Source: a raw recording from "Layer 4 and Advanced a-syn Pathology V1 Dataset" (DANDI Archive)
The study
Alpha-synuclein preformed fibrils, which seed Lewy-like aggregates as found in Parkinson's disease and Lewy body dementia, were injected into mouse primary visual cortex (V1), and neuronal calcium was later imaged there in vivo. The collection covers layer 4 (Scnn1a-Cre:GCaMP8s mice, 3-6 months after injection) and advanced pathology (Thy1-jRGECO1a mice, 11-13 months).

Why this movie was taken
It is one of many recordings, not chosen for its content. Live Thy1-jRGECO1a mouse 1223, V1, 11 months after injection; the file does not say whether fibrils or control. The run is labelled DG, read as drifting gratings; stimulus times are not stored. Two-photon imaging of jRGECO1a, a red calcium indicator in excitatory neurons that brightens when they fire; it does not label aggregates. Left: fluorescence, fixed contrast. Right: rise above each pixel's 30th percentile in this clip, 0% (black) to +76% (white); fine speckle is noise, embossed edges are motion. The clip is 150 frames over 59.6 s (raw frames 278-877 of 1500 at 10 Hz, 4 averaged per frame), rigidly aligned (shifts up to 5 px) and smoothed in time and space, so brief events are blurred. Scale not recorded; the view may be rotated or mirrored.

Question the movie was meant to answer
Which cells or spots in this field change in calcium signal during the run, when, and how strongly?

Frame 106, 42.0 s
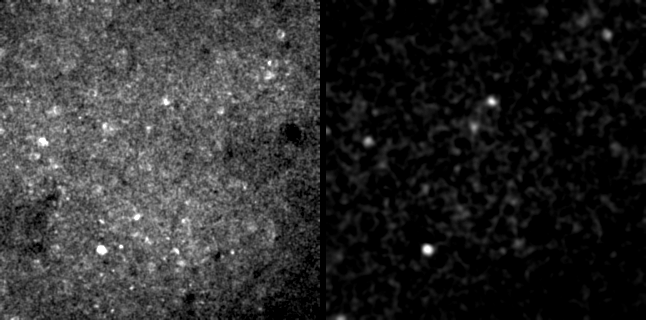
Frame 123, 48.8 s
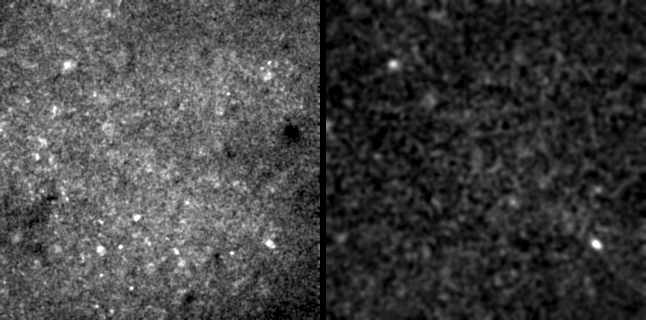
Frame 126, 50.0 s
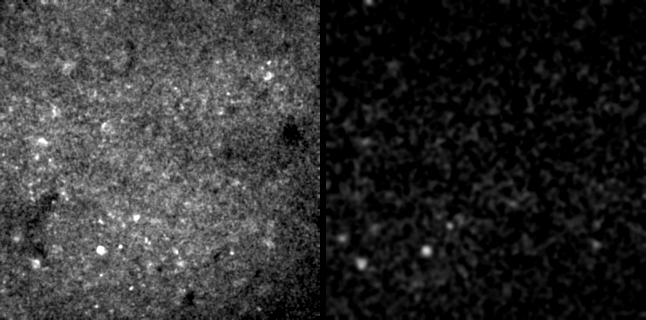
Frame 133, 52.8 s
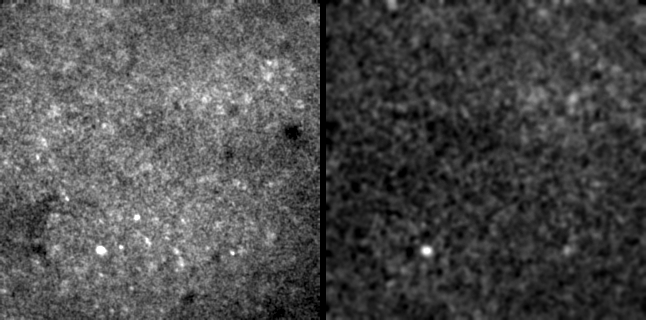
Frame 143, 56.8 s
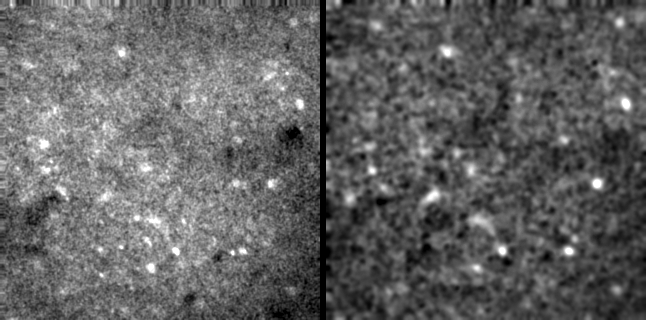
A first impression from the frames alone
Nearly the same constellation of sites appears in both movement episodes. Seen: at 38.8 s the rise map shows an upper-left site, a lower-middle site, a site below the vessel gap, a broad lower-right rise and a weak site above the gap. At 54.4-56.8 s rises return at closely matching positions, now stronger and sustained. Both periods have top-edge motion streaks, and several of these sites are inconspicuous in most of the clip. The notes treat the episodes separately. Inference: either one ensemble is recruited by running or arousal, or the same axial displacement twice exposes one neighbouring plane. The upper-left member fires again at 59.6 s, when landmarks look normal, so at least that one is probably a real active cell in or near this plane. Running is known to raise activity in mouse V1, but no behaviour is recorded here.

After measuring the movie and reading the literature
Active brain cells and shifting focus look alike
In one minute of imaging of one mouse's visual cortex, seven spots brightened in both of two apparent movement periods; image detail suggests the focus slipped to a similar depth each time, yet at least four spots brightened more in the first period than that slip predicts.

Depth, running and stimulus order cannot be tested here: there is no stack, second colour or behaviour record, and only two episodes in one clip.

The observation holds in part of its detail. Seven of 21 first-episode peaks recur within about two pixels. Six of the fifteen strongest recur, above the maximum of five in 421 calm window pairs. But four strong cells do not recur, and three of the seven also fire in calm frames.

The reader offered an ensemble or a shared displacement. My reading is both. The best evidence for a shared change of plane is fine texture away from active cells: the two pairings of the episodes are the most alike of 300 window pairs, and remain so after removing blur, lateral shift, clipped pixels and weakly active areas. Landmarks also dim: 54 of 75 lie below their calm brightness in the first episode and 62 of 75 in the second, with 8 and 35 beyond 3 SD. This is not clipping or field brightness.

Three measurements weaken it. In the 28 cleanest landmarks the shared pattern (r = 0.47) is no better than controls. The pattern outlasts the brightness recovery. And a ring-shaped cell whose dark nucleus fills in the second episode, which I first took as decisive, can partly be imitated by blur, is partly clipped, and is matched by only 13 of 135 ring-like cells. Depth change is therefore the likeliest reading, not a demonstrated one.

Real firing is better supported. Four of seven sites (upper-left, gap-left, ring, inner) exceed a displacement-only prediction for the first episode under all three ways of setting the gain. Upper-left rises again once landmarks have recovered, and gap-left fades while displacement is large. Gap-right, lower-right and lower-middle do not exceed the range of predictions; gap-right and lower-right are the likeliest arrivals from another depth, and lower-middle fires throughout.

Processing could contribute. Four raw frames are averaged and then smoothed, so motion within an average is hidden; rigid alignment makes the top-edge streaks. It could not create site overlap beyond calm pairs, but it limits the depth test. The 60-second excerpt limits the count to two.

No other movie could test it (0 of 5). The nearest paper opened, PMC7318612, already shows running-linked focus shifts imitating V1 activity; PMC5030095 shows running-linked excitation. What is left is one example. Nothing here bears on alpha-synuclein. A co-activation analysis of this clip should exclude or depth-correct roughly frames 93-103 and 133-146.

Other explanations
1. Axial displacement alone exposing one static plane (about 12%). For: shared texture; gap-right, ring and lower-right follow displacement (R2 0.79, 0.75, 0.70). Against: 4 of 7 sites exceed prediction under all gain rules; upper-left rises in restored focus.
2. State-recruited firing with blur or in-plane motion, no consistent depth change (about 15%). For: field brightness is raised in both episodes; weak firing in unmasked cells could create shared texture; clean landmarks and the ring do not settle it. Against: texture match survives strict masks and blur/shift removal; simulated isotropic and directional blur predicts landmark pattern poorly (r at most 0.32). Measured residual lateral shifts stay within about 1 px, but motion inside a four-frame average is not measurable here.
3. The same grating shown twice (about 3% as main cause, may contribute). Field brightness cycles at 3.9 s, near 4 s in 3 of 3 other-mouse grating runs, not resolved in the second grating run of this mouse. Episodes are about 16 s apart. Against: calm similarity at 16 s is 0.05, no higher than other lags; gratings would not dim landmarks. Stimulus order is unknown, so untested directly.
4. Chance or display artefact (under 1%); sites are visible in the fluorescence panel.

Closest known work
PMC7318612 (Ryan 2020; opened, passages), the nearest: same - mouse V1, gratings, running shifts focus by several microns and changes signals as activity would, and displacement at rest reproduces it. Differs - synaptic boutons, depth measured with a vessel stack; says somata are usually little affected. Left as new here: only a single-clip example in jRGECO1a cells, without measured depth. 
PMC5030095 (opened, passages): same - running raises V1 excitatory responses during visual stimulation (47% of excitatory cells). Differs - behaviour recorded; no depth question in passages read. 
PMC8643497 (opened by word search, mostly references seen): cortical calcium imaging after alpha-synuclein seeding in striatum, not V1. 
PMC6181368 (abstract only): the mouse line.

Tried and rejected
- Early-template residual correlation (0.22) was biased by slow drift; replaced by warped, leave-pair-out tests.
- Ring nucleus closing as decisive proof of depth change: withdrawn after blur and clipping checks.
- Field brightness or display clipping as cause of landmark dimming: rejected. Simulated blur as cause of landmark pattern: rejected.
- Grating repeat after 16 s: no calm peak.
- Field matching to other movies: failed.
- Texture pairs in other movies were unwarped, some with broad spread; not used as evidence.
- First motion script crashed, replaced. Landmark dip at frame 150 is shared with frame 1 (clip ends, less smoothing), not counted.

